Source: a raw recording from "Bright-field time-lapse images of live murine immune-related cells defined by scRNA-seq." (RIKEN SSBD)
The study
Single live mouse cells were filmed in bright field, then isolated by an automated cell picker and profiled by single-cell RNA sequencing, which gave each cell its type. One set covers three cell lines (T cell, leukemia, hematopoietic progenitor), the other primary blood CD4+ T, CD8+ T and B cells.

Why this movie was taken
It is one of many recordings pairing a live cell's appearance with its sequencing-defined type. This cell was assigned to the T cell line; the three lines were apparently imaged as a mixture (inferred from the file name). Nikon Ti2-E inverted microscope, 20x objective, one focal plane, greyscale transmitted light with no fluorescent marker; brightness is optical contrast and depends on focus. 30 frames, 1 min apart, 0 to 29 min. The field is a 32 x 32 µm crop, enlarged 4x from 100 x 100 pixels (0.08 µm per pixel as shown), so fine detail is limited. Contrast is fixed; no frames were dropped or averaged. The crop appears to be re-centred on the cell each frame, so travel across the dish cannot be read. No treatment or stimulus is recorded; medium, temperature and substrate are unknown.

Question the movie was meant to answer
What do the outline, size and internal texture of this single cell look like in bright field, and do they change over 29 min?

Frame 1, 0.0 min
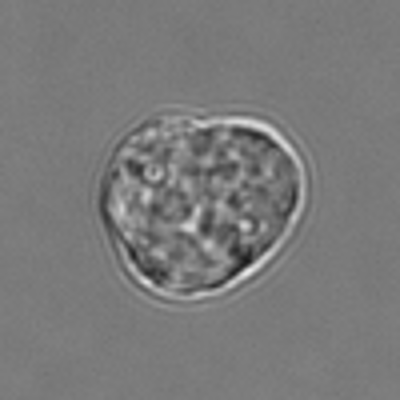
This is a single mouse T cell from a cultured line, living without neighbours in view. A lymphoblast-like cell of this kind normally has a large nucleus surrounded by cytoplasm with mitochondria, vesicles and often lipid droplets, all enclosed by a membrane over a thin actomyosin cortex. Cortical tension tends to round the cell, while local actin assembly or weakening of the cortex pushes the edge out. With no stimulus recorded, the movie probes how much this resting balance and the cell's contents change on their own over 29 min, before sequencing identifies the cell.

The cell now looks intact and probably viable: a continuous boundary encloses dense, textured contents, with no detached fragments or blebs. It measures roughly 16 by 14 µm, much larger than a typical resting primary T cell (about 6–8 µm), as expected of a growing, cycling line. It is not a perfect sphere; a smooth, blunt bulge meets a finer, granular margin at a shallow notch, suggesting uneven cortical tension or a slight protrusion, though edge tilt and focus could contribute. Small ring-like and bright bodies inside are probably vesicles or lipid droplets. The nuclear border cannot be traced, so cell-cycle stage remains open.

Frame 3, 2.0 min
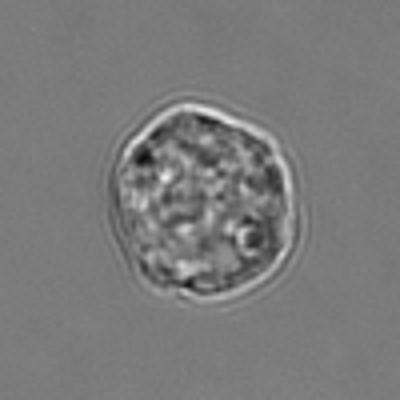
The T cell is remodelling its edge within a minute, so its cortex is mechanically active rather than at rest. By 1 min the blunt bulge present at the start has become a smooth cap with few granules, set off from the granular body by a notch on each flank. The cell's length stays near 16 µm, so the bulge was narrowed and reshaped rather than pushed farther out. By 2 min that cap is gone, and the cell has a more compact, faceted outline, about 14 by 16 µm, with a small new notch elsewhere on its margin.

Such a cap suggests a bleb-like protrusion: pressure drives cytoplasm outward where the cortex is weak, then actin and myosin rebuild beneath the membrane and pull it back. In other cells bleb retraction takes about 1–2 min (PMC4632591), which fits. An actin-driven lobe, or the cell rolling, could look similar.

Near the former cap, a ring about 2–2.5 µm across with a dark centre now stands out. It may be a vacuole or macropinosome, but a compact bright body lay there earlier, so a focus shift is possible. The boundary stays continuous, with no sign of lysis.

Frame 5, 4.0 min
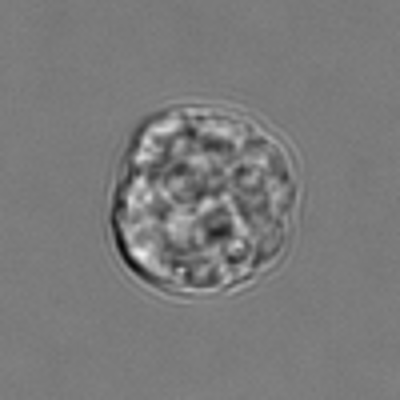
The T cell keeps reshaping its surface without a clear net change in size, as expected if its cortex is tightening and yielding locally around a nearly constant volume. At 3 min it still has the faceted outline, with one broad, smooth shoulder. By 4 min the facets have softened into a rounder body of about 14.5 by 15 µm, edged by several shallow lobes and a small indentation. Probably myosin-driven tension is pulling in the old corners while weaker patches bulge slightly. No large cap like that at 1 min has re-formed, so a regular bleb cycle is not established.

The contents look coarser, and the rim's contrast changes around much of the cell at once. Rolling or a height change, bringing another layer into focus, explains this better than every organelle rearranging in a minute. The 2 min ring is not clear at 3 min, and a smaller, bright-centred ring nearby at 4 min cannot be matched to it, which weakens the idea of a newly formed vacuole.

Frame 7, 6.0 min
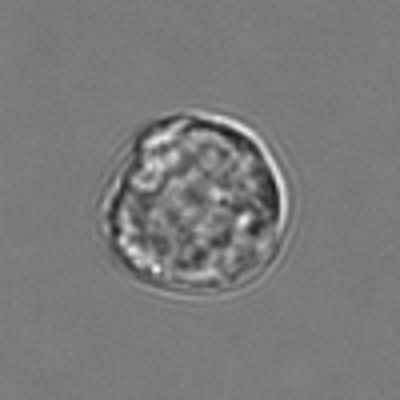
The T cell keeps exchanging one surface bulge for another, so its cortex seems to yield at different sites rather than at one fixed front. At 5 min it has a blunt lobe beside a flattened, slightly concave flank. By 6 min that lobe and concavity have smoothed into a rounder body about 14 µm across. On the opposite flank, a thin, granule-free crescent about 1 µm deep now lies outside the dark border of the body.

The crescent could be an early bleb, with membrane lifted off the cortex and fluid entering before granules can follow. A thin actin-driven fold, or an edge at another height, could look the same.

Small bright bodies, perhaps lipid droplets, stay clustered along one margin from 4 to 6 min. If they are the same bodies, the cell has not rolled far, so real edge remodelling becomes more likely. A dark dot at 5 min and a ring near that site at 6 min may be one vesicle or droplet at different focus, but cannot be matched with confidence.

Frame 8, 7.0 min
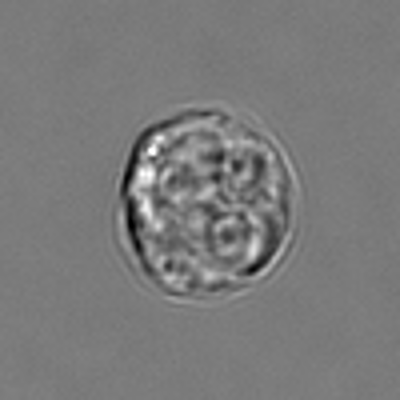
The T cell has probably turned or changed height, since its edge and contents changed together within a minute while its size held at about 14 by 15 µm. The crescent at 6 min is gone, and a row of bright bodies, perhaps lipid droplets, now lines one flank. These could be the clustered bodies of 6 min carried tens of degrees round the margin. Other bright material already lay within about 1–1.5 µm of part of this flank, however, so the match is not unique and the amount of turning is open. My 6 min suggestion that the cell had not rolled far is neither confirmed nor excluded, and some apparent bulge turnover may be rotation. Cortical remodelling may still contribute: a small step in the margin separates a dark-edged flank from a paler, shallow lobe.

Two rounded structures about 3–4 µm across now stand out inside, the clearer one a set of concentric rings around a dark centre. They could be vacuoles or large endosomes. Nested rings also arise around a small refractile body out of focus, so rolling or a height change could reveal them without new vacuoles forming. The boundary remains traceable, with no spilled contents.

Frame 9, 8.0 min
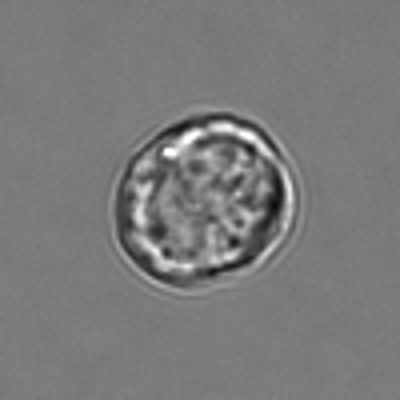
The T cell has probably turned or shifted in height again, because its rim and whole interior changed together. Its outline went from nearly round to a smooth oval of about 15 by 13 µm with little change in projected area, so either a new face of an oval cell came into view or its cortex drew in along two flanks. The two ringed structures seen at 7 min are gone, leaving finer texture with small dark dots. Vacuoles 3–4 µm wide are unlikely to empty or fuse away without trace in a minute, so this favours small refractile bodies passing out of focus.

A bright band now follows much of the margin just inside its dark border, with a dark inner contour along part of it. This may outline a body about 10 µm across, perhaps the large nucleus with a thin shell of cytoplasm, but edge fringes from a steep, rounded side could look the same.

The cortex still appears uneven: on one flank a pale, smooth crescent lies outside the dark border, starting at a slight step, as at 6 min. It could be a shallow bleb or a tilted edge. The outline remains continuous, so the membrane shows no sign of rupture.

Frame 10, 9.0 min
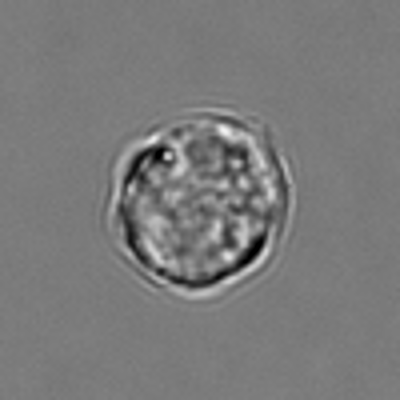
The T cell has probably shifted in height or rocked slightly rather than rolled far, because one landmark held its place while almost everything around it changed. A compact bright body under 1 µm across, perhaps a lipid droplet, sits by the same flank as at 8 min, now beside a dark patch. If it is the same body, little rotation occurred. The continuous bright inner band and dark inner contour have gone, so my possible 10 µm nucleus at 8 min now looks more like edge fringes, and the nuclear border remains unresolved.

The cell stays about 14 µm across, but its margin has broken into shallow lobes: dark arcs end at small steps, and pale crescents lie outside them on several flanks. Where a crescent stood at 8 min, part of the flank now has a thin dark edge farther out. Cytoplasm may have filled a shallow bleb, with cortex rebuilding beneath its membrane, though a focus-driven contrast change could mimic this.

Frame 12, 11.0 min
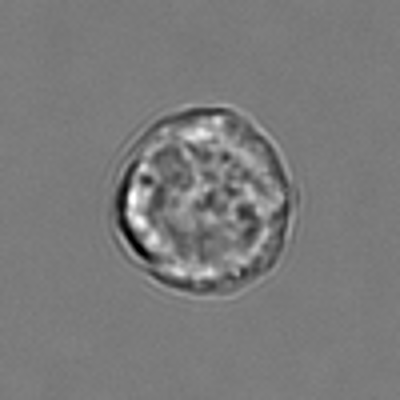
The T cell is moving its contents as well as its edge. The compact bright body, perhaps a lipid droplet, shifted about 2.5 µm along the flank by 10 min with its dark neighbour, while nearby rim landmarks stayed roughly in place. This could be organelle transport or cortical flow, since tens of nanometres per second is ordinary for cytoskeletal movement, but rolling about a tilted axis remains possible. At 11 min a dark dot lies in nearly the same place, so it may be the same droplet at another focus.

The lobes seen at 9 min smoothed by 10 min. At 11 min two sparsely granular margins, 1–2 µm wide, meet at a small notch, consistent with shallow bulges of peripheral cytoplasm. A pale inner contour encloses most of the granular interior, as at 8 min. Its return makes a real nuclear or cytoplasmic boundary somewhat more credible, though the rim's dark-bright order also reversed, suggesting refocusing. Size stays near 14–15 µm, giving no sign of swelling or division.

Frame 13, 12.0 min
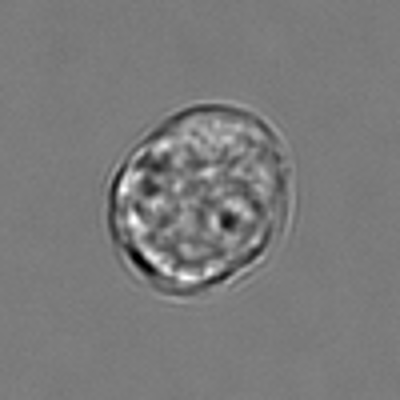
The T cell has pulled in along two opposite flanks and become slightly oval, so tension in its cortex is probably uneven around the surface. Its outline went from nearly round to about 13 by 16 µm, with straightened flanks. One of the shallow bulges at 11 min flattened and the notch beside it disappeared, while the broad end on the other side of that notch now holds fine, pale-textured cytoplasm right up to its margin. Retraction of one bulge and refilling of the other would fit myosin-driven tightening pushing cytoplasm toward weaker cortex, but a tilt of an already oval cell could give the same shape.

A dark body about 1.5 µm across with a bright surround has sharpened about 1.5 µm from a dark patch seen at 11 min. It may be the same vesicle or droplet, moved and refocused, so a new vacuole need not have formed. The pale inner contour is broken at the broad, pale end but persists along one flank and around the narrower end. A real inner boundary therefore remains possible, though bright fringes inside a steep edge would look the same.

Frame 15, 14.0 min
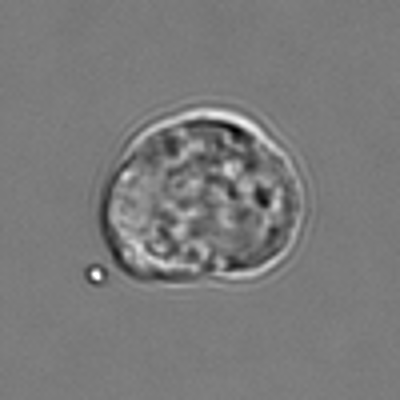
The T cell is reshaping as well as probably rolling, and its cortex again seems to be holding unevenly. Its oval rounds up by 13 min, with one side flattened, and by 14 min it has lengthened along a different axis to about 16 by 14 µm. The two darkest internal bodies do not turn together with that axis; if correctly matched, both shift 2–3 µm the same way, so simple in-plane rotation cannot explain the shape. Rolling out of the plane or cytoplasmic flow could carry them.

At 14 min, a notch separates a dark-edged lobe holding pale, fine cytoplasm from a smooth, bright-edged one. A local band of cortical contraction could indent the margin this way, squeezing fluid cytoplasm into weaker flanks, though the differing rims suggest the lobes lie at different heights. With no matching notch opposite, cleavage is not indicated.

A bright particle under 1 µm now lies just outside the cell. No release was seen, so drifting debris is likelier than a shed vesicle.

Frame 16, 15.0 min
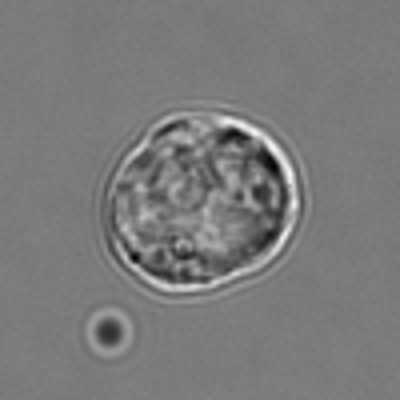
The T cell has relaxed one indentation and formed another bulge, and this time real cortical remodelling explains it better than rolling. The notch at 14 min has opened into a shallow, broader concavity, while across the cell a blunt lobe now rises from a new step in the margin. Two dark internal bodies on one flank keep their places and spacing to within about 0.6 µm, so that side barely turned. The constriction has probably slackened, letting cytoplasm spread into the gap, but the cell stays oval at about 16 by 14 µm, so its elongation has outlasted the notch. The formerly dark-edged lobe now has a bright rim, suggesting its edge also changed height.

The particle outside has moved about 5 µm relative to the cell, so it is not firmly attached. Brownian motion or fluid flow could carry it that far, and because the view follows the cell, so could movement of the cell itself. If it is the same particle, defocus turned a bright spot under 1 µm into a ring about 3.5 µm wide, which further weakens the vacuole reading at 7 min.

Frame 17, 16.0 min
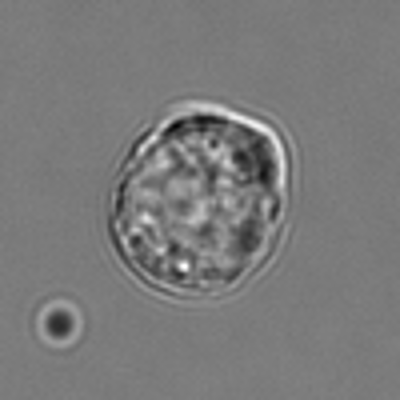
The T cell has drawn in one flank and gathered a broad, smooth-edged cap beside it, so its cortex has probably tightened in one sector while yielding in the next. It narrows from about 14 to 13 µm across while staying near 16 µm the other way, and its long axis swings by about 35°. The shallow concavity seen at 15 min is now a nearly straight flank, and the separate lobe across the cell has merged into a cap ending at small steps on both sides. Peripheral cytoplasm pushed from the tightened flank could fill it, though partial rolling could also expose such a profile.

A ring under 2 µm wide at 15 min is replaced about 1.5 µm away by a compact bright body, probably the same droplet or vesicle at a different height. The outside particle shifted another 4 µm relative to the cell but kept almost exactly the same ring pattern. A body this small drifting freely would be expected to change height too, so it has probably settled on the dish and part of its shift may be the cell's own movement. The focal plane therefore barely moved, and turning or height change of the cell better explains the new contents.

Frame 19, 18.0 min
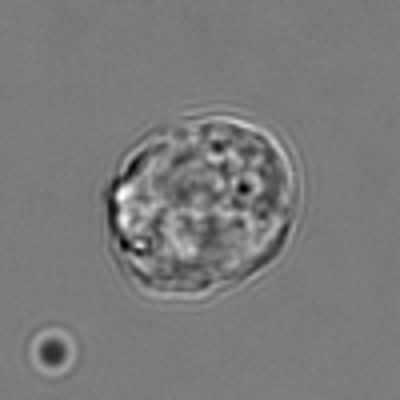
The T cell first smoothed its cortex over, then let it become uneven again, consistent with contraction and yielding that shift around the surface. By 17 min the cap seen at 16 min had blended into one end of a smooth egg shape with straightened flanks. By 18 min that end has rounded, the opposite flank is more angular, and a shallow lobe ends at a small step. The cell measures about 16 by 13.5 µm at both times. It has now stayed oval since 14 min, with its long axis shifting by no more than about 40°, so this elongation outlasts the minute-by-minute notches and lobes.

Several bright bodies now lie just inside the angular flank's dark edge, probably vesicles or droplets brought there by rolling or cortical flow. A bright body and its dark neighbour at 17 min give way to a ringed dark dot 1–2 µm away, possibly the same object at another height. The outside particle's unchanged ring pattern again favours turning or height change of the cell over focal drift.

A faint rounded area 4–5 µm wide stays near the cell centre at 17 and 18 min; it could be part of the nucleus, but its identity is uncertain.

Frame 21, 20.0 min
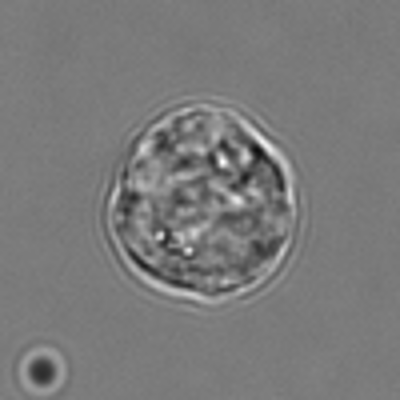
The T cell has lost the oval shape it held from 14 to 18 min, probably as tension became more evenly spread and its cytoplasm relaxed outward. By 19 min it is diamond-shaped, about 15 µm across both ways, with blunt lobes between straightened or notched flanks. A dark-centred body and a bright one on opposite sides stay within about 1.5 µm of their 18 min positions, so much of this is real reshaping rather than a large roll. By 20 min the diamond has become a pear shape with no added elongation, still about 15.5 by 15 µm. Its notches do not form a paired furrow, so cleavage is not indicated.

The contents change more in the second minute. The dark body gives way to bright ones about 2 µm away, and the bright body to two small spots, perhaps droplets that had overlapped. The outside particle's ring pattern holds and it has moved little relative to the cell, so partial rolling or a height change within the cell is likely. The faint central area seems to persist at 19 min but is lost at 20, leaving the nucleus unresolved.

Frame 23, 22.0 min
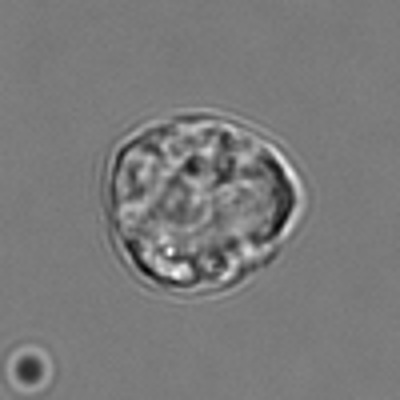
The T cell has become lobed on several flanks at once and relaxed within a minute, probably as bands of actomyosin tightened and then slackened. At 21 min, two notches lie nearly opposite each other with a broad concavity between them, setting off smooth lobes; each indentation is only about half a micrometre deep. By 22 min the notches have filled, leaving a smooth oval with one blunt point, about 15.5 by 14.5 µm. The near-opposite notches could have been mistaken for a cleavage furrow, but they opened instead of deepening. A thin granular margin now lies outside the dark border where the concavity was, consistent with cytoplasm refilling that flank.

The lobed flank keeps its dark inner band, and the bright body and neighbouring ring, perhaps droplets, probably shift only 2–3 µm the same way. Partial rolling or flow may contribute, but a large turn is unlikely. A rounded central area 4–5 µm wide appears again at 21 and 22 min, making a real structure, perhaps nuclear, somewhat more credible.

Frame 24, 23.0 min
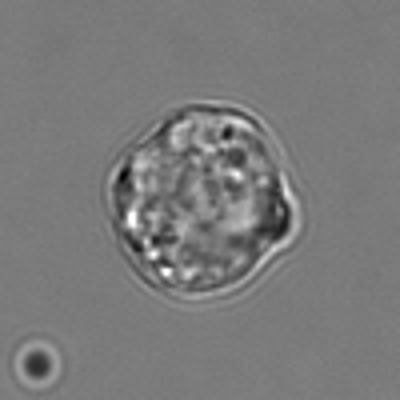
The T cell has narrowed its blunt point into a distinct lobe, probably because cortical tension rose beside it while the tip stayed weaker. The broad dark-edged end at 22 min is now a knob about 6 µm wide and 1–1.5 µm proud of the margin, with a step on one side and a shallow concavity on the other. A third flank has also flattened, and the cell's longest dimension, about 15.5 µm, now runs nearly across the knob rather than toward it, with about 14 µm the other way. Cytoplasm has thus probably been redistributed without net swelling.

The lobe keeps its dark inner band in nearly the same sector, so a large turn is unlikely. Elsewhere, compact bright bodies, perhaps droplets, now line a longer stretch of one margin, and the ring beside them is lost. Because the outside particle's pattern is unchanged, partial rolling or internal flow probably explains this better than focal drift. The rounded central area is no longer clear, weakening the nuclear reading again.

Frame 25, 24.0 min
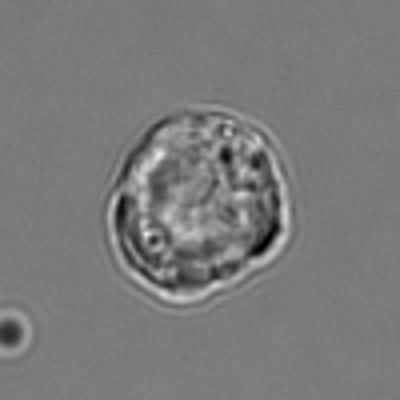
The T cell has pulled its lobe back within a minute of narrowing it, as a weak patch would if actomyosin rebuilt beneath its membrane. The knob seen at 23 min is now a broad, low shoulder, and the concavity beside it has largely filled, leaving a shallow notch nearer the adjoining rounded end. On the opposite flank a step now sets off a smooth lobe. The cell is about 15.5 by 13.5 µm with its projected area almost unchanged, so cytoplasm has probably been shared out again without net swelling. The shoulder's dark inner band lies about 2 µm farther round the margin, so some rolling could also flatten the knob's profile.

The row of compact bright bodies has given way to a dark-centred ring about 2 µm wide near one of their places, probably a droplet or vesicle at another height. After several minutes of moving little relative to the cell, the outside particle shifts 3–4 µm to the edge of view. The visible part of its pattern is unchanged, again favouring turning or height change of the cell over focal drift. If the particle rests on the dish, the cell itself has probably moved. A faint curved line now lies near the cell centre; it could be a nuclear fold or edge, but is too indistinct to identify.

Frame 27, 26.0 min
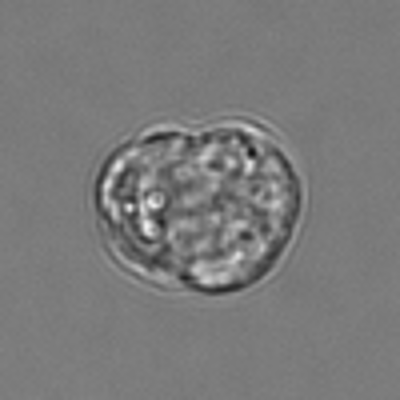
The T cell compacted with little turning, then lengthened while probably also losing height. At 25 min its shoulders had flattened into a body about 14 by 14.5 µm, with one notch, and the dark-centred ring of 24 min stayed within about 0.5 µm of its place, so that change was real reshaping. By 26 min the cell is about 16 by 13.5 µm, with a notch on one long flank and a step almost opposite. It gained nearly 2 µm in length but lost almost no width, and its projected area grew by about 10%. A squeeze around the middle therefore cannot be the whole cause; flattening, or an elongated body tipping onto its side, could add to it. The paired indentations lie roughly across the long axis, as an early cleavage furrow might, but neither is deep. A similar pair opened again by 22 min, so I still favour transient contraction.

Two compact bodies, perhaps droplets, keep about 2–2.5 µm between them while the nearest end advances roughly 2 µm beyond them. One changes from dark-centred to bright, so height probably changed too; with the outside particle out of view, focal drift cannot be excluded.

The faint line at 24 min matches the edge of a smooth area 4–5 µm wide at 25 min, perhaps nuclear, but it is lost at 26.

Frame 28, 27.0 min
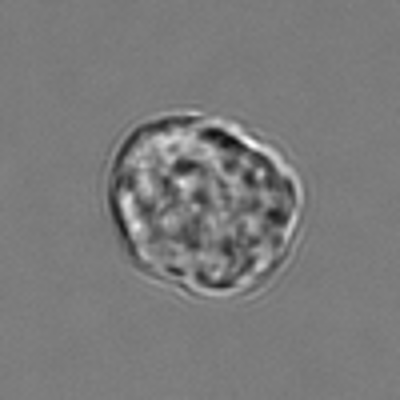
The T cell has partly relaxed its elongation, probably as the contractile tension around its middle slackened and cytoplasm flowed back from the ends. It shortens from about 16 by 13.5 µm to roughly 15.5 by 14 µm with its projected area nearly unchanged, so it is still mildly oval and shows no sign of net swelling. The notch on one long flank has opened to a slight step, while the step almost opposite stays close to its old place. The paired indentations therefore did not deepen, which further weakens the cleavage reading from 26 min. A neighbouring flank is now straightened over about 7 µm, perhaps where cortical tension has risen next.

The three compact bright bodies at one end are no longer recognisable, and bright material now hugs the nearby margin; it cannot be matched to them. Several flanks have also exchanged dark rims for bright ones. Partial rolling or a height change explains this better than loss of droplets, though with the outside particle absent, focal drift remains possible. The nucleus is still unresolved.

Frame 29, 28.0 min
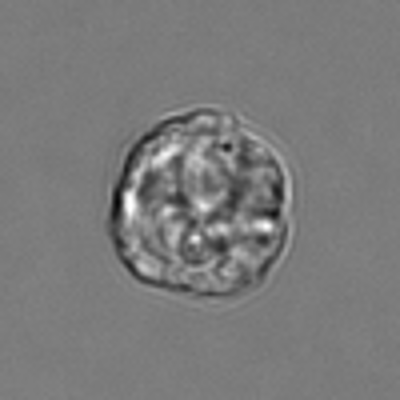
The T cell has evened out its surface further, probably because the uneven cortical tension behind the last elongation has mostly relaxed. The flank straightened at 27 min is now gently convex, and the step on the opposite side has merged into a smooth margin, so any rise in tension on that flank was brief. Only a low shoulder and a slight notch remain. The cell is now nearly round at about 14.5 µm both ways, having shortened and widened slightly without a change in projected area, and shows no sign of cleavage or rupture.

Its contents change more than its outline: fine mottling gives way to coarser bright and dark bodies, including a ring about 2.5–3 µm wide around an off-centre bright spot, and a compact dark dot. These are probably vesicles or droplets seen at another height after partial rolling, since building them all within a minute is unlikely; without the outside particle, focal drift could also contribute. A rounded area about 4–5 µm wide again lies near the centre. Its recurrence modestly supports a real structure, but nucleus, vacuole and optical ring remain indistinguishable.

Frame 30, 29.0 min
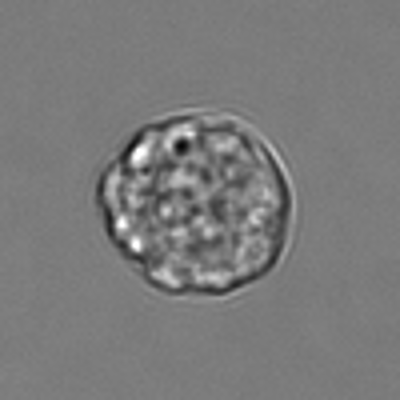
The T cell has roughened its surface again within a minute of smoothing it, so the 28 min relaxation was only a pause; its cortex probably keeps tightening in some sectors while neighbouring ones yield. One flank now carries several small lobes separated by steps and a notch, and across the cell a thin, granule-free crescent lies outside the dark border, perhaps a shallow bleb or a tilted edge. The cell measures about 15.5 by 14.5 µm.

Its coarse bodies have given way to fine mottling, with compact bright ones along the lobed flank. A larger dark dot lies about 3.5 µm from the earlier one; if it is the same droplet, it moved and changed height. Rolling or refocusing explains this best, and the loss of the central rounded area leaves the nucleus unresolved.

Over 29 min the cell repeatedly reshaped without sustained polarity, net swelling, division or visible rupture. Bright field alone cannot fully separate that remodelling from rolling.

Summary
This single T cell from a cultured line behaved as a pressurised body within a restless cortex. Actomyosin tension probably drew in some sectors while cytoplasm bulged into weaker ones, but neither protein was labelled.

The bulge present at the start became a blunt cap by 1 min and was gone by 2 min. Pale crescents at 6 and 8 min could be shallow blebs or tilted edges. A notch at 14 min opened by 15 min, but the cell then held a mild oval shape, about 16 by 13–14 µm, from 14 to 18 min before rounding at 19 min. Notches at 21 min opened by 22 min, a knob at 23 min flattened by 24 min, and an elongation at 26 min had gone by 28 min. The surface was lobed again at 29 min. Deformation recurred throughout rather than building up.

The contents changed too abruptly for organelles to be rebuilt. From 15 to 24 min a particle outside the cell kept the same focus, so partial rolling, height changes and perhaps cytoplasmic flow explain this better than focal drift. No sustained front, division or rupture appeared.

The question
The movie answers this partly. The outline is rounded but irregular, and it clearly changes from minute to minute: compare the blunt bulge at 0 min, the oval at 16 min, the knob at 23 min and the near-round cell at 28 min. Across its longer and shorter axes the cell spans about 13–16 µm. Projected area fell by about 15% over the first 7–9 min, recovered by 14–20 min and dipped briefly at 25 min. Changing edge focus may contribute, and cell height, and so volume, is unmeasured.

The interior is granular, with compact bright or dark bodies and rings, probably droplets or vesicles. Its appearance changes throughout, but real rearrangement cannot be separated from rolling and focus. Another recording assigned to the same line kept one dark body recognisable for nearly all of its 29 min while the outline deformed, so such loss of landmarks is not inevitable. The nucleus is never resolved. One cell cannot show whether these features distinguish the T cell line.

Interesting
1. Cortical indentations formed and opened within about a minute without any recorded stimulus, clearly so at 21–24 min, yet an oval shape lasted about five minutes (14–18 min). Two timescales may be at work: brief local contractions and slower changes of whole-cell tension or tilt. Other cells recorded from this line also change outline, so this is not peculiar to one cell. It could be spontaneous contractility or a response to handling. I am fairly confident that reshaping is real, but not of its mechanism. Imaging labelled F-actin, myosin and membrane every few seconds, with and without myosin or ROCK inhibition, would test this.

2. Compact refractile bodies repeatedly lay along one margin (4–7, 18, 23 and 29 min). They could be droplets or vesicles held in a cytoplasmic pocket beside an off-centre nucleus. Confidence is low, because rolling changes which side is seen. Lipid and lysosome dyes, a nuclear stain and z-stacks would identify them.

3. A rounded area 4–5 µm wide recurred near the centre (17–19, 21–22, 25 and 28 min). It could be part of the nucleus, a large nucleolus, a vacuole or an optical ring. Confidence is low; a live DNA dye with quantitative phase imaging would decide.

